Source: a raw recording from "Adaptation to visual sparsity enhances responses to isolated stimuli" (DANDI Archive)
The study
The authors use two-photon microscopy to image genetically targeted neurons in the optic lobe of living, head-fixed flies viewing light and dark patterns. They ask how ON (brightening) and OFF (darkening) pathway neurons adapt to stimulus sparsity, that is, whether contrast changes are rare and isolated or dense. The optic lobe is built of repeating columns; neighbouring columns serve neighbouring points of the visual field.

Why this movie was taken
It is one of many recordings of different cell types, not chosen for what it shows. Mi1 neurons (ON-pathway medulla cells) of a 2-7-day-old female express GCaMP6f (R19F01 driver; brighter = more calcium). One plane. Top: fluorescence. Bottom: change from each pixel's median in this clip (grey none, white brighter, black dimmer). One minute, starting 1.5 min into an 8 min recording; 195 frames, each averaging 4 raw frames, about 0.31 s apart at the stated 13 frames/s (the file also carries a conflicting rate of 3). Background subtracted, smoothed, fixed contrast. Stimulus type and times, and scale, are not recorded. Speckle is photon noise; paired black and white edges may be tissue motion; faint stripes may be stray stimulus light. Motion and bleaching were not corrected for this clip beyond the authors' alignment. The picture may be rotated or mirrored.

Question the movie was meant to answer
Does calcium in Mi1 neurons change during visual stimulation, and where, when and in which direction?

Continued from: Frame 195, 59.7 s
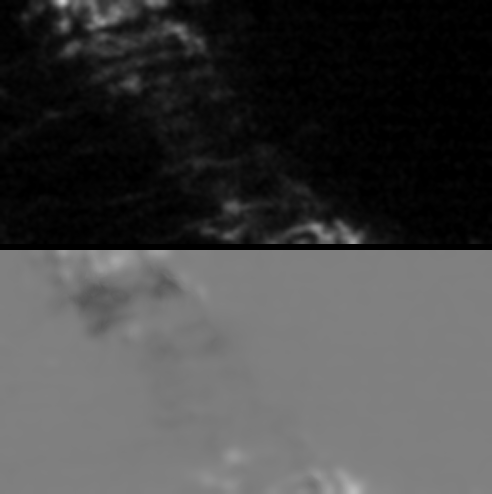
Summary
Mi1 cells carry the ON signal through each medulla column. From other work, brightening quiets L1; less inhibition through GluClα, with a contribution from GABA through Rdl, lets Mi1 admit calcium (PMC6845231) and excite T4 (PMC5435463). Here GCaMP6f rose and fell repeatedly by groups of columns, usually together in arbors along both margins and the rungs between, as expected if whole cells respond.

Broad responses came at 3.7-5 s and 9.5-10.8 s, with the middle columns held high between them. At 15-16 s calcium rose at the middle and toward the opposite end before the end group, which stayed high with ripples until 20 s; every column then fell. From 23 to 27 s the two ends alternated about once a second. Cycles at 36.9 and 38.5 s reached the end group slightly first. From 43.7 to 48.6 s, repeated pulses, mostly 0.6-1.5 s apart, passed inward from the opposite end through the middle to the end group. Both ends were high around 52-55 s, fell by 57.2 s and were partly recovering by 59.7 s. Changing local light is the probable driver.

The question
Partly answered. Mi1 calcium clearly changes in both directions, with rises within 0.3-1 s and falls as fast as 0.3-0.6 s between pulses. The end group is at about 40% of its median at 0.0 s, twice median at 16.0 s, three times at 45.2 and 47.4 s, and near 30% at 57.2 s. Alternation between the ends at 23-27 s, and sequences at 44-48 s, remain when tissue displacement is allowed for, so they are not an image-wide artefact. Relative to their own medians the middle columns change about as much as the rest, reaching three times median at 4.3 and 9.8-10.2 s. Sideways slides of the tissue near 21.5, 35.7 and 50 s make the extreme-end knots and nearby fibres unreliable then. Two other Mi1 recordings of the study show repeated pulses too, shared by most columns and regularly spaced, about 2 s apart in part of one and 6 s in the other; this suits stimulus drive. Without stimulus times, the movie cannot show that light caused any given rise, establish ON polarity, or test adaptation to sparsity. All times rest on the stated 13 frames/s.

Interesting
1. Activity crosses columns repeatedly and in order, with about 0.3 s from the opposite end to the middle and another 0.3 s to the end group at 44-48 s, but with the end group slightly first at 37-39 s. Moving or successively lit patterns could do this. I am fairly sure of the inward sequence at 44-48 s, less sure of the direction elsewhere, and not of the cause. Faster imaging with logged stimulus times, plus a recording in darkness, would test it.

2. The middle columns' floor drops abruptly: above median until about 20 s, then about half of median between pulses. Pulses there still reach two to two and a half times median at 45-47 s, and the low levels at the two ends do not fall in step, so uniform bleaching or lost responsiveness is unlikely. The end of a steady local light is a good guess; slower adaptation or a lasting focus change is possible. Repeated identical flashes with a calcium-independent marker would separate these.

3. One middle arbor and its fibre rise together at 33.5 s to more than six times median and decay over about 8 s, outlasting several end-group cycles. The rise begins before the tissue slides, and slides at 21.5 and 50 s do not light them, so I am fairly confident this is calcium, probably in one cell. Lasting local light or intrinsic activity could cause it. Steady local light, and a recording in darkness, would test that.

